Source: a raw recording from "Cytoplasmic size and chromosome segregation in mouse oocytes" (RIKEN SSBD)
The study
The authors artificially halve or double the cytoplasm of mouse oocytes, film controls alongside, and test whether cytoplasmic size affects the spindle, which forms without centrosomes, and chromosome segregation in meiosis I.

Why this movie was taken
It is one of many raw recordings collected to compare oocytes of different cytoplasmic size; the file name links it to Figure 1C. Whether this oocyte is halved, doubled or a control was not recorded. Left panel: confocal fluorescence, a maximum projection of 11 planes 4 µm apart, so depth is lost. The archive names no markers: green (EGFP channel) is probably spindle microtubules and magenta (mCherry channel) probably chromosomes, both inferred. Right panel: transmitted light, middle plane only. 200 frames, about 5.04 min apart, 0 to 1003 min; the stage at the first frame is not recorded. The field is 53 µm (0.119 µm per pixel) and may not hold the whole cell. Whole-field jumps are probably the microscope re-centring. Images are smoothed, with gamma 0.8 and fixed contrast; bleaching is uncorrected. Thirteen frames are missing and black.

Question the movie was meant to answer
How do the spindle and chromosomes behave over time in this oocyte, and does chromosome segregation occur, when and how?

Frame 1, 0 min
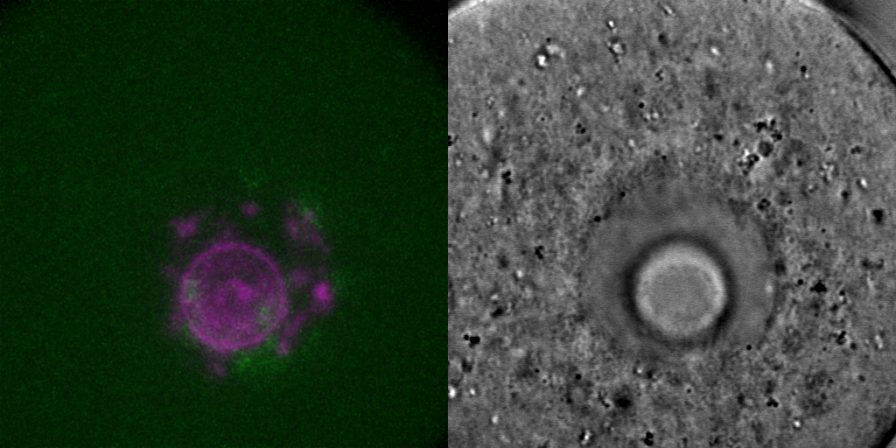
This is a mouse oocyte still arrested in prophase of meiosis I, with its large nucleus, the germinal vesicle, intact: transmitted light shows a smooth, organelle-free nucleus about 22 µm across, holding one prominent nucleolus. The probable chromatin marker forms a shell around that nucleolus, with further clumps elsewhere in the nucleus. This is the "surrounded nucleolus" arrangement, which in other work marks fully grown, transcriptionally quiet oocytes competent to mature. The probable microtubule marker is diffuse in the cytoplasm, with faint patches beside the nucleus that may be microtubule-organizing centres (MTOCs); there is no spindle.

Normally, rising CDK1 activity breaks down the nuclear envelope and condenses the paired homologues (bivalents). Lacking centrioles, the oocyte builds its spindle from many MTOCs and from microtubules nucleated around chromosomes, then sorts these into two poles. The spindle migrates to the cortex, and once the checkpoint is satisfied, APC/C activation lets separase cut arm cohesin. Homologues part, and one set leaves in a small polar body.

The experiment asks whether cytoplasmic volume, which sets the supply of spindle components and dilutes nuclear and checkpoint factors, alters this sequence. The cell extends beyond the field, so I cannot tell whether this oocyte was halved, doubled or left as a control.

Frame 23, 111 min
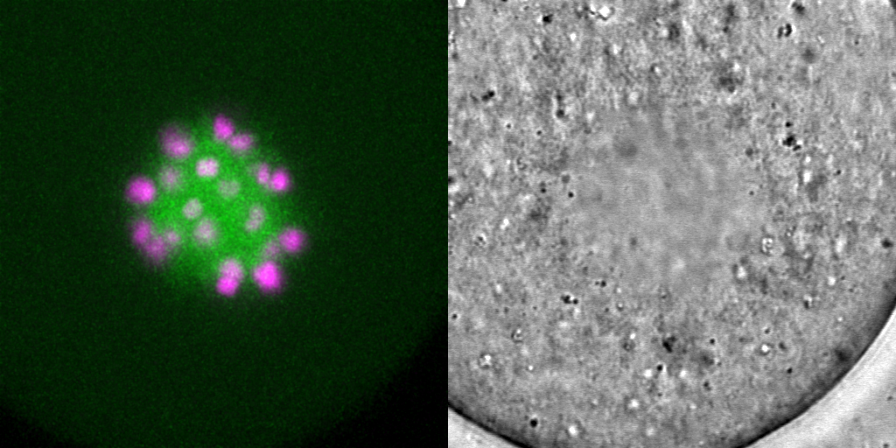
The oocyte has resumed meiosis and reached early prometaphase. Its nuclear envelope broke down between 10 and 15 min: at 10 min nucleus and nucleolus were still sharply outlined in transmitted light, and by 15 min both had gone and the chromatin had drawn in from about 23 to 15 µm. By 25–35 min it formed a tight, condensed cluster with only faint microtubules. This fits CDK1 activation and gives a start time for timing segregation.

The fast phase followed. At 40 min separate chromosome bodies could be told apart, and by 55 min a dense microtubule mass filled the former nuclear region and the chromosomes had spread apart. Since then it has mainly rounded into a ball about 17 µm across, with discrete chromosome bodies, probably bivalents, around its rim; those over its middle may lie on its upper or lower surface. In other mouse oocytes, Ran-GTP around chromosomes promotes this microtubule growth, and chromosomes are carried to the ball's surface, probably by microtubule-based pushing and chromokinesins.

No two poles or chromosome alignment are visible yet. An organelle-poor zone still surrounds the ball, well away from the visible cortex.

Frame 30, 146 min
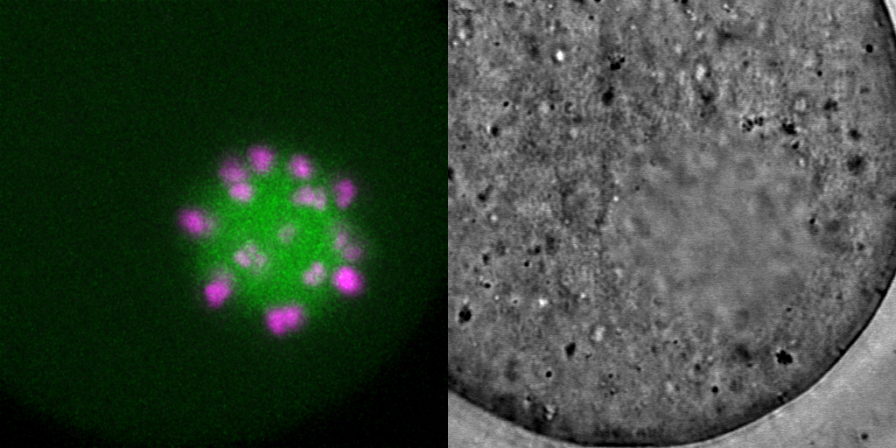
The oocyte is still in prometaphase, rearranging its chromosomes on a microtubule ball that has grown only slightly and has no two poles. Fewer chromosome bodies now lie over the ball's middle, about four instead of six or seven, while most sit at its rim, often beside a neighbour. In other mouse oocytes chromosomes gather into a "prometaphase belt" around the ball before it elongates. This clearing could be the start of such a belt seen along the future spindle axis, but rotation or overlap in the projection could also explain it. The two-lobed bodies may be bivalents or close neighbours, and are not evidence of segregation.

The ball and its organelle-poor zone have also moved off-centre, gradually bringing the ball's centre from roughly 29 to 20 µm from the nearest visible cortex, independent of re-centring. Directed spindle migration normally follows bipolarization, so this is probably early cytoplasmic drift, or the cell rolling so that an existing offset comes into view.

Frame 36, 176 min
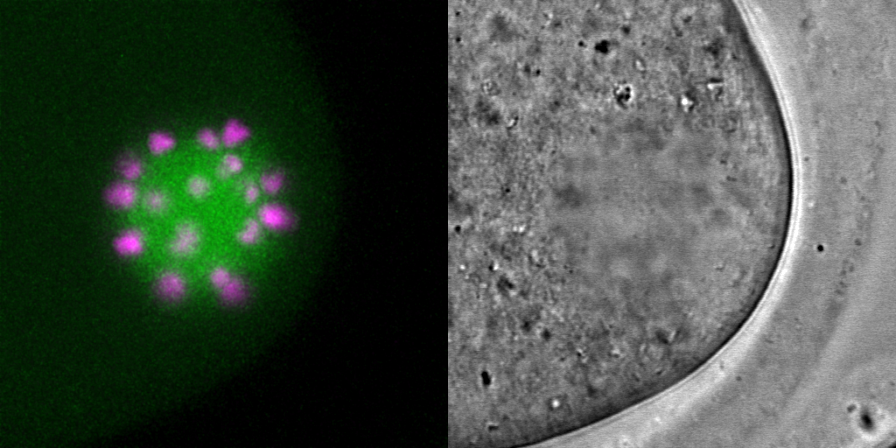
The oocyte is still in prometaphase, and its spindle has not become bipolar. The microtubule mass remains a round ball, about 18–19 µm across between opposite rim chromosomes in both directions, with no focused poles. In other mouse oocytes, MTOC sorting and outward sliding by kinesin-5 drive elongation; here, neither has yet produced a visible axis.

The chromosomes keep shifting around the ball's surface but do not congress. Most stay near the rim, and three still lie over its middle, with several more just inside the rim. The clearing I suggested as a possible start of a prometaphase belt has therefore not progressed, so rotation or projection overlap now explains it better. Two-lobed bodies come and go as they turn or overlap, with no sign of homologues separating.

The ball's centre came from about 20 to 17 µm of the nearest visible cortex by 166 min, then stayed there. Without an elongated spindle, this is more likely slow cytoplasmic drift or cell rolling than directed migration.

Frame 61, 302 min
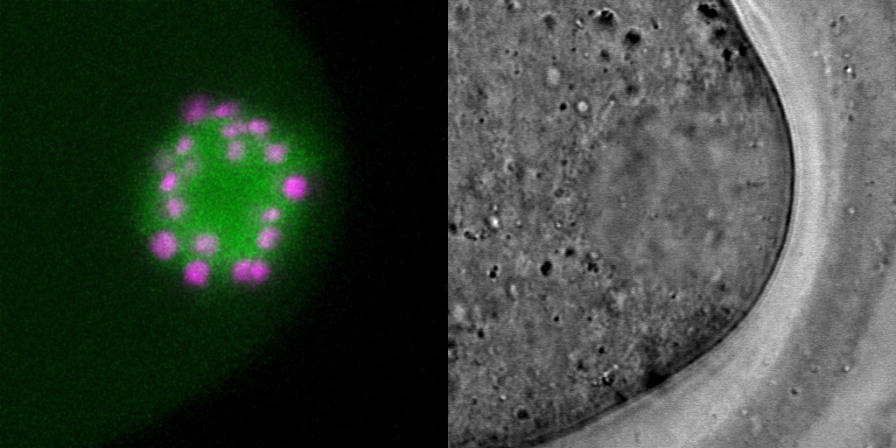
The chromosomes have cleared the middle of the microtubule mass and now form a ring, probably a prometaphase belt seen roughly end-on. At 217–242 min a two-lobed body still lay over the middle; one compact body remained by 262 min, that region's chromosomes then shifted toward the rim, and by 302 min the middle was empty. This revives the belt idea I had set aside, because a ball with chromosomes over its whole surface would not show an empty middle from any angle.

The ring is about 15–16 by 19 µm, narrower than before in one direction, and microtubules now extend past the chromosomes on those narrower sides. The microtubule mass, still round at 267 min, is slightly oval from 282 min, about 23 by 20 µm. The spindle may therefore be starting to lengthen, perhaps along a tilted axis partly hidden by the projection, but I cannot identify two poles. There is no metaphase plate or homologue separation almost 5 h after envelope breakdown.

The spindle's centre moved slowly from 17 to about 14 µm from the cortex, mostly after 217 min, so drift and early migration both remain possible.

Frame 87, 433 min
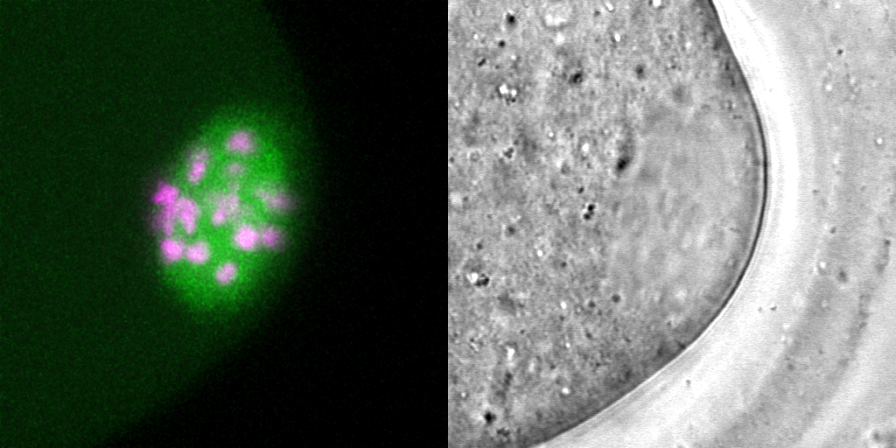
The oocyte is lengthening its spindle while still in prometaphase. The microtubule mass, about 23 by 20 µm at 302 min, becomes a clear oval roughly parallel to the nearest cortex by 318–328 min, then lengthens and slims to about 25 by 16 µm by 378–433 min. This is reshaping rather than tilting alone, since turning an already elongated spindle would change its apparent length but not its width. Sustained outward sliding by kinesin-5, which elongates the round spindle in other mouse oocytes (PMC12457643), together with MTOC sorting, probably drives this.

My end-on belt reading was too firm: chromosomes lay over the middle again by 323 min, then over most of the spindle until 423 min, so any belt had tilted or loosened. By 433 min they span about 18 µm of the long axis, down from about 23 µm, leaving broad, chromosome-free microtubule caps at both ends. This suggests bipolar poles and early congression, though so far in a single frame. There is no metaphase plate or homologue separation.

The spindle's centre has moved from about 14 to 11 µm from the cortex, and its organelle-poor zone now nearly touches it. Gradual migration, probably actin-dependent, is now more plausible, though rolling remains possible.

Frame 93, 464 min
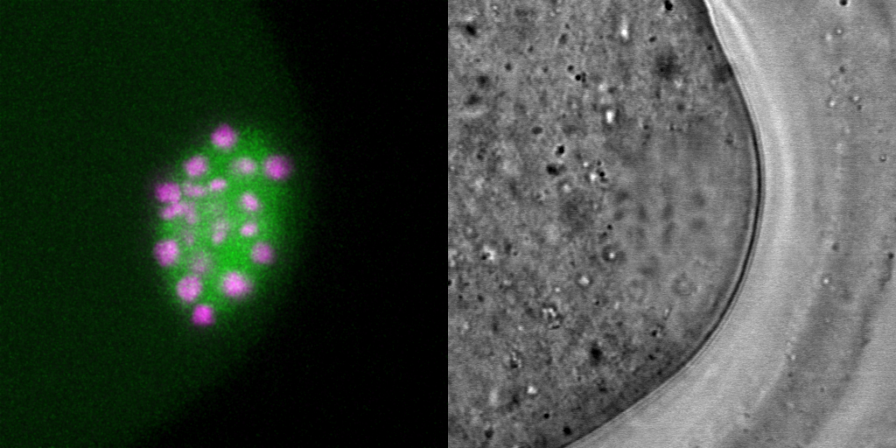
The oocyte briefly lines up its chromosomes, then loses the alignment. At 438–444 min the chromosomes form a band about 14–15 µm deep across the spindle's middle, leaving broad microtubule caps at both ends, and several bodies are elongated along the axis. This strengthens the case for a bipolar spindle and suggests bivalents under tension from opposite poles.

From 449 min they disperse quickly, spanning about 23 µm by 454 min and reaching both ends by 464 min. This is unlikely to be normal anaphase: many bodies remain in the middle, no two groups have formed, and I count about 18–20, near the 20 bivalents expected rather than 40 homologues. Nor does turning toward an end-on view explain it, because that would foreshorten the spindle toward its own 15–16 µm width, whereas the microtubule mass stays 23–24 µm long throughout. The chromosomes have therefore really scattered along the axis, some as far as the poles, probably because kinetochore attachments failed or were released for correction; the movie does not report attachments. Disordered segregation is not excluded. The spindle stays about 10–11 µm from the cortex.

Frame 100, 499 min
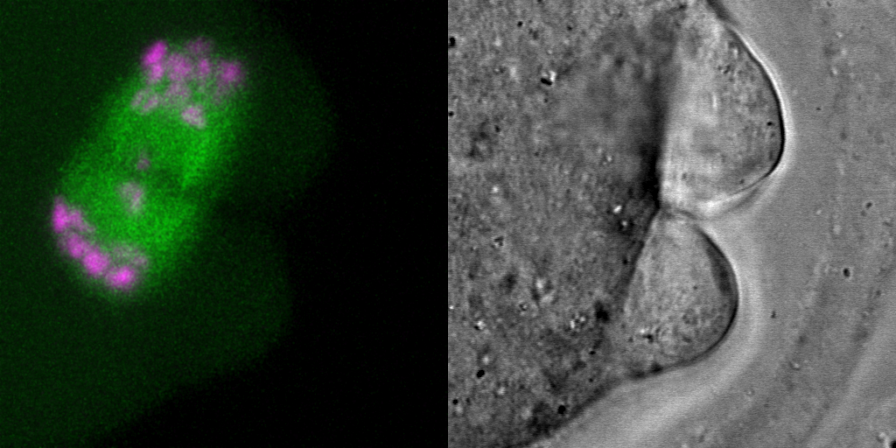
The oocyte enters anaphase I between 489 and 494 min, roughly 8 h after envelope breakdown. First its chromosomes realign, narrowing from about 24 to 12–13 µm along the spindle and restoring chromosome-free caps. The scattering at 464 min was therefore reversible and not segregation, and the spindle stayed about 24 µm long, so alignment was lost and regained on an intact spindle.

By 494 min two groups are parting, consistent with separase cutting arm cohesin, and the spindle has already lengthened from about 24 to 30 µm. The groups are about 24 µm apart five minutes later and sit at the ends of a spindle about 32 µm long, so both poleward movement and spindle elongation probably contribute. Segregation is uneven: an arc of several bodies lags at 494 min, and two remain between the groups at 499 min. They may be late homologues or unseparated bivalents.

The cortex flattens, then bulges beside each group, with a furrow facing the midzone. In other oocytes, chromatin Ran-GTP and central-spindle RhoA signalling drive such changes. The spindle still lies roughly parallel to the cortex, and no polar body has separated.

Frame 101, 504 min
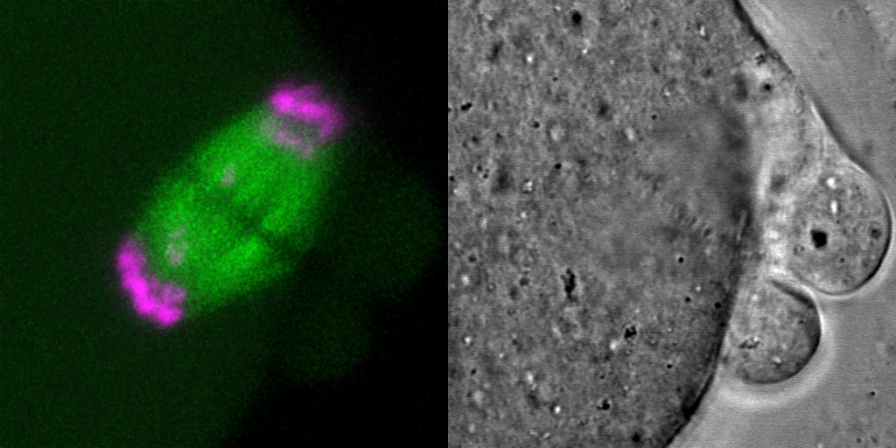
The oocyte is in late anaphase I: its chromosome groups have moved from about 24 to 28 µm apart and packed into dense bars at the spindle ends, while the spindle itself lengthens only slightly, to about 34 µm. Rapid parting has therefore slowed, and most of this gain is poleward travel.

The two lagging bodies have moved apart, from about 5 to 10 µm, and now lie on opposite sides of the midzone. They may be homologues of one late-resolving bivalent. The body nearer the deeper group is larger and two-lobed, so their identities remain uncertain.

A narrow microtubule-poor line now crosses the midzone, deepest on its cortical side, probably marking central-spindle reorganization.

The spindle is turning oblique to the cortex, bringing one group within a few micrometres of it. The two cortical bulges have narrowed into rounded, chromosome-free protrusions, probably contractile blebs. Neither is yet a polar body.

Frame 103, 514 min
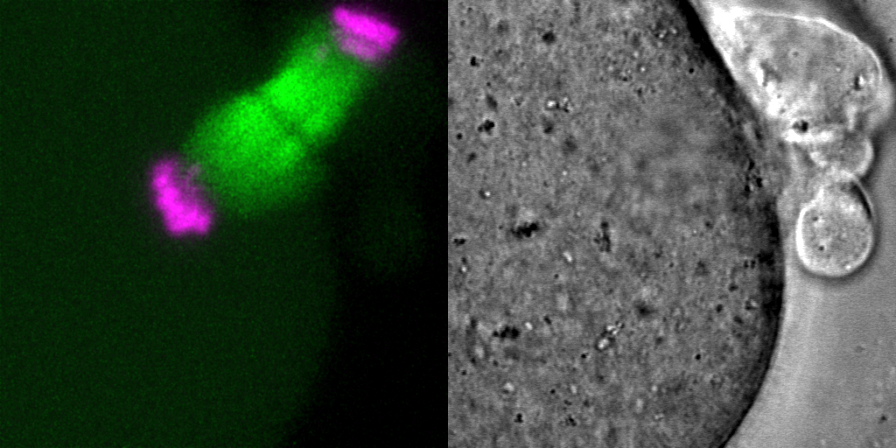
The oocyte is now beginning to form its first polar body around the outer chromosome group. That group and the outer half-spindle lie within a broad new protrusion, while the inner group stays about 17 µm deep in the cytoplasm. The spindle has therefore turned enough to send one set outward.

Separation slows from about 28 to 30 µm by 509 min, then stops. Over the next 5 min the spindle midzone narrows from about 13 to 9 µm, near the protrusion's base, and the adjacent microtubules brighten. A RhoA-driven actomyosin ring is probably compacting central-spindle microtubules there. The microtubule-poor line now crosses nearly the whole midzone, perhaps where dense antiparallel-overlap proteins exclude the marker.

The two lagging bodies have almost rejoined opposite groups, supporting late-separating homologues and leaving no visible chromatin in the midzone; equal segregation remains unproven. The chromosome-free protrusions shrink, as expected for transient blebs. Microtubules still span the neck, so cytokinesis is incomplete.

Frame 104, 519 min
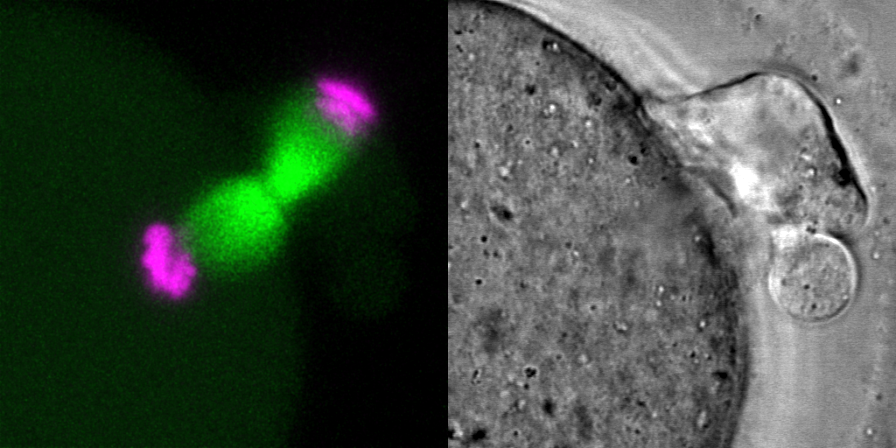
The oocyte is now constricting its spindle through the neck of the forming polar body. The midzone narrows from about 9 to 4 µm in 5 min, turning the spindle into an hourglass, while the two chromosome groups stay about 28–30 µm apart, so cytokinesis proceeds without further separation. The waist lies at the protrusion's base, between the chromosome sets, as expected if a RhoA-driven actomyosin ring is closing there. Microtubules are brightest on both sides of the waist, probably bundled into an early midbody; the microtubule-poor line has shrunk with the waist.

The outer set lies inside the protrusion and the inner set remains in the oocyte. The lagging bodies have largely merged with their groups and no chromatin crosses the neck, making a cut through chromosomes unlikely, though equal numbers are not shown.

I called the chromosome-free protrusions shrinking blebs, but one persists as a 10 µm sphere beside the protrusion; it may be a cytoplasmic fragment. Microtubules still bridge the neck, so abscission has not occurred.

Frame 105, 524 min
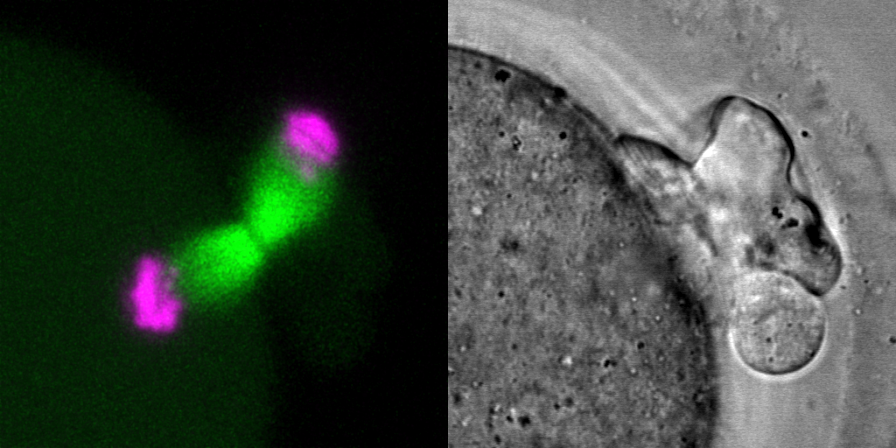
The oocyte's cleavage has slowed to a late stage, with the spindle remodelling around an almost closed neck. Its waist stays near 4 µm after halving in the previous interval, perhaps because packed central-spindle microtubules resist the ring. They remain brightest on either side, with the microtubule-poor line now clear across the waist. This supports an early midbody, whose overlap proteins may exclude the marker.

The inner half-spindle slims from about 11 to 8 µm, consistent with microtubule loss or tighter bundling. The chromosome groups draw in from about 28 to 26 µm as the spindle bends at the neck, so outward elongation is over, though tilting contributes to the projected distance.

The outer set compacts into an oval within the future polar body, with one faint body trailing toward the spindle, perhaps a late homologue. No chromatin occupies the neck. The polar body's surface becomes notched and lobed, suggesting uneven cortical contraction, and the neighbouring sphere persists. Microtubules still reach both sides of the waist, so abscission is not shown.

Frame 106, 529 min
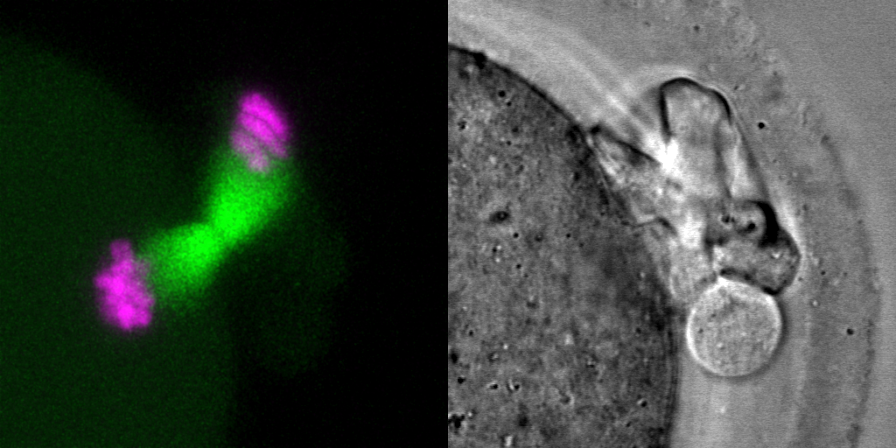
The oocyte is still holding its spindle through a nearly closed neck, so abscission is not shown. The waist stays near 4 µm for a second interval and microtubules remain brightest on both sides of it, supporting a stabilized early midbody that resists further constriction. The microtubule-poor line is less distinct, so the overlap zone may be changing or simply tilting.

The chromosome groups draw in slightly further, from about 26 to 25 µm, as the spindle relaxes or tilts. Both groups look looser: the inner bar broadens and becomes lumpy, and the outer oval, which I read as compacting, now appears as parallel bars with a fainter part toward the spindle. Rotation probably explains much of this, because a tilted set sampled in planes 4 µm apart can look striped; real decompaction is less certain. The trailing outer body lies against its group, and no chromatin occupies the neck.

The polar body's surface is more creased and its lobe narrower, suggesting continued uneven cortical contraction, while the neighbouring sphere stays about 11 µm across.

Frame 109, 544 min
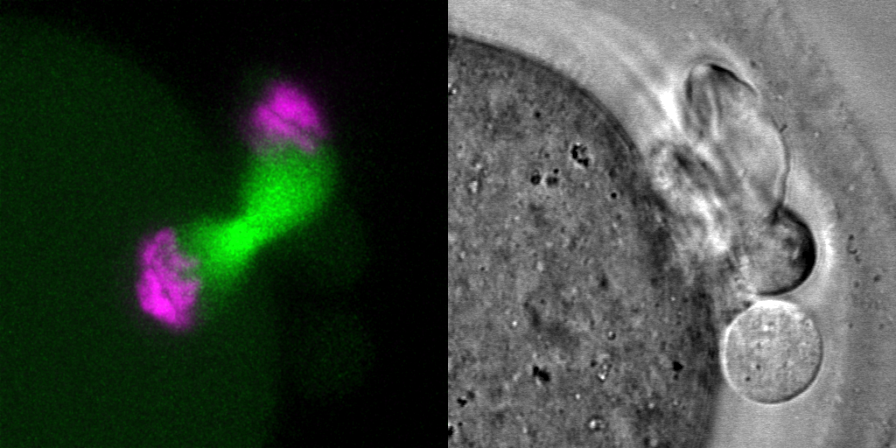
The oocyte is still holding its spindle through a nearly closed neck, but the midzone has reorganized. The waist stays near 4 µm and the chromosome groups stay about 24–25 µm apart. The microtubule-poor line fades by 539 min, and the two bright flanks become one focus at the waist, mainly on its oocyte side. Microtubules may be compacting into a tighter midbody, though tilt or depth could hide the line. The outer half-spindle stays broad but dims, suggesting looser or fewer microtubules there. A continuous bridge means abscission is still not shown.

The inner chromosome set curves around the spindle end, while the outer set turns more crosswise and its trailing part merges into it. The outer stripes persist as it turns, favouring a tilted set sampled in separate planes over decompaction. No chromatin enters the neck.

The polar body's outer lobe becomes smoother and the dark lobe beside it rounds up, suggesting that uneven cortical contraction is easing. The neighbouring sphere persists.

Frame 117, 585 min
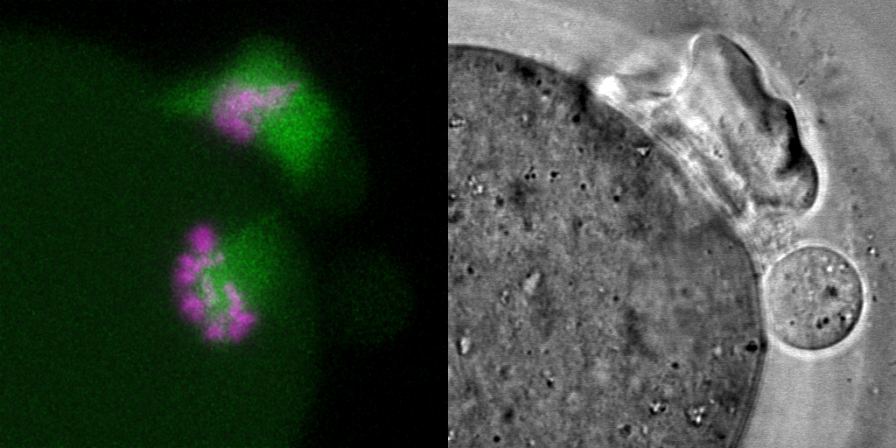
The oocyte has dismantled the microtubule bridge to its polar body, about 90 min after anaphase began. Up to 570 min the waist thins from about 4 to 2 µm, with the bright focus beside it on the oocyte side, so my early midbody had tightened rather than stalled. By 580 min the focus is gone, a gap of a few micrometres separates two tapered microtubule masses, and both halves dim. This probably reflects rapid central-spindle disassembly, though a depth shift may add to the dimming. Abscission of the membrane is likely but not shown.

The retained chromosomes open into a crescent and, by 585 min, resolve into small separate bodies curving around the remaining microtubules. No nucleus re-forms. In other oocytes CDK1 activity rises again and a meiosis II spindle assembles directly; this may be its start. In the polar body, microtubules now spread past the chromosomes.

The polar body rounds by 570 min but is creased again by 580, so the easing of contraction I suggested was temporary.

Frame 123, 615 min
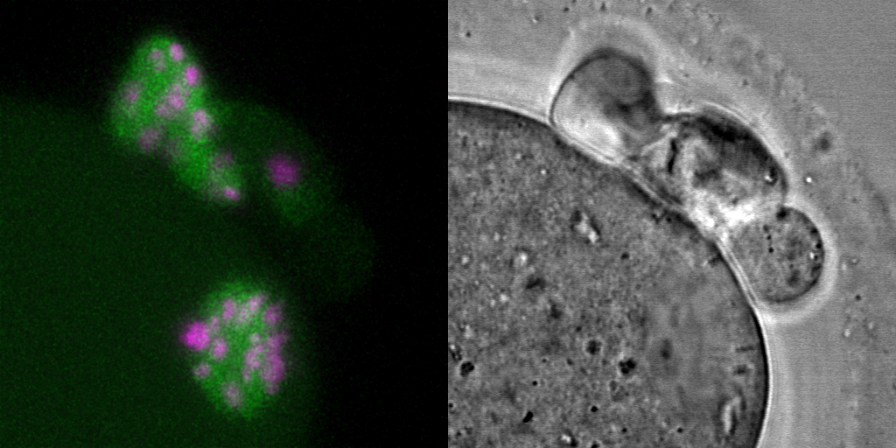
The oocyte has gone straight into meiosis II prometaphase, building a new spindle around its retained chromosomes, as I suggested. The crescent closes into a ring around a growing microtubule mass by 595–600 min, then chromosomes spread over a ball about 12 by 16 µm. No nucleus re-forms, consistent with CDK1 rising again and chromatin promoting microtubule growth. A chromosome-free end at 605–610 min is lost by 615, so rotation is as likely as early bipolarity.

The polar body does much the same: its chromosomes loosen by 600 min and scatter as small bodies through a dense microtubule mass. It then pinches into two lobes, probably by cortical contraction. Most chromatin and microtubules occupy one; a single chromatin body, visible by 610 min, lies isolated in the dimmer other. Whether membrane divides them is unclear.

A smooth, continuous oocyte surface now faces the polar body, strengthening the case for abscission. Overlapping bodies prevent a reliable count, so equal segregation remains unproven.

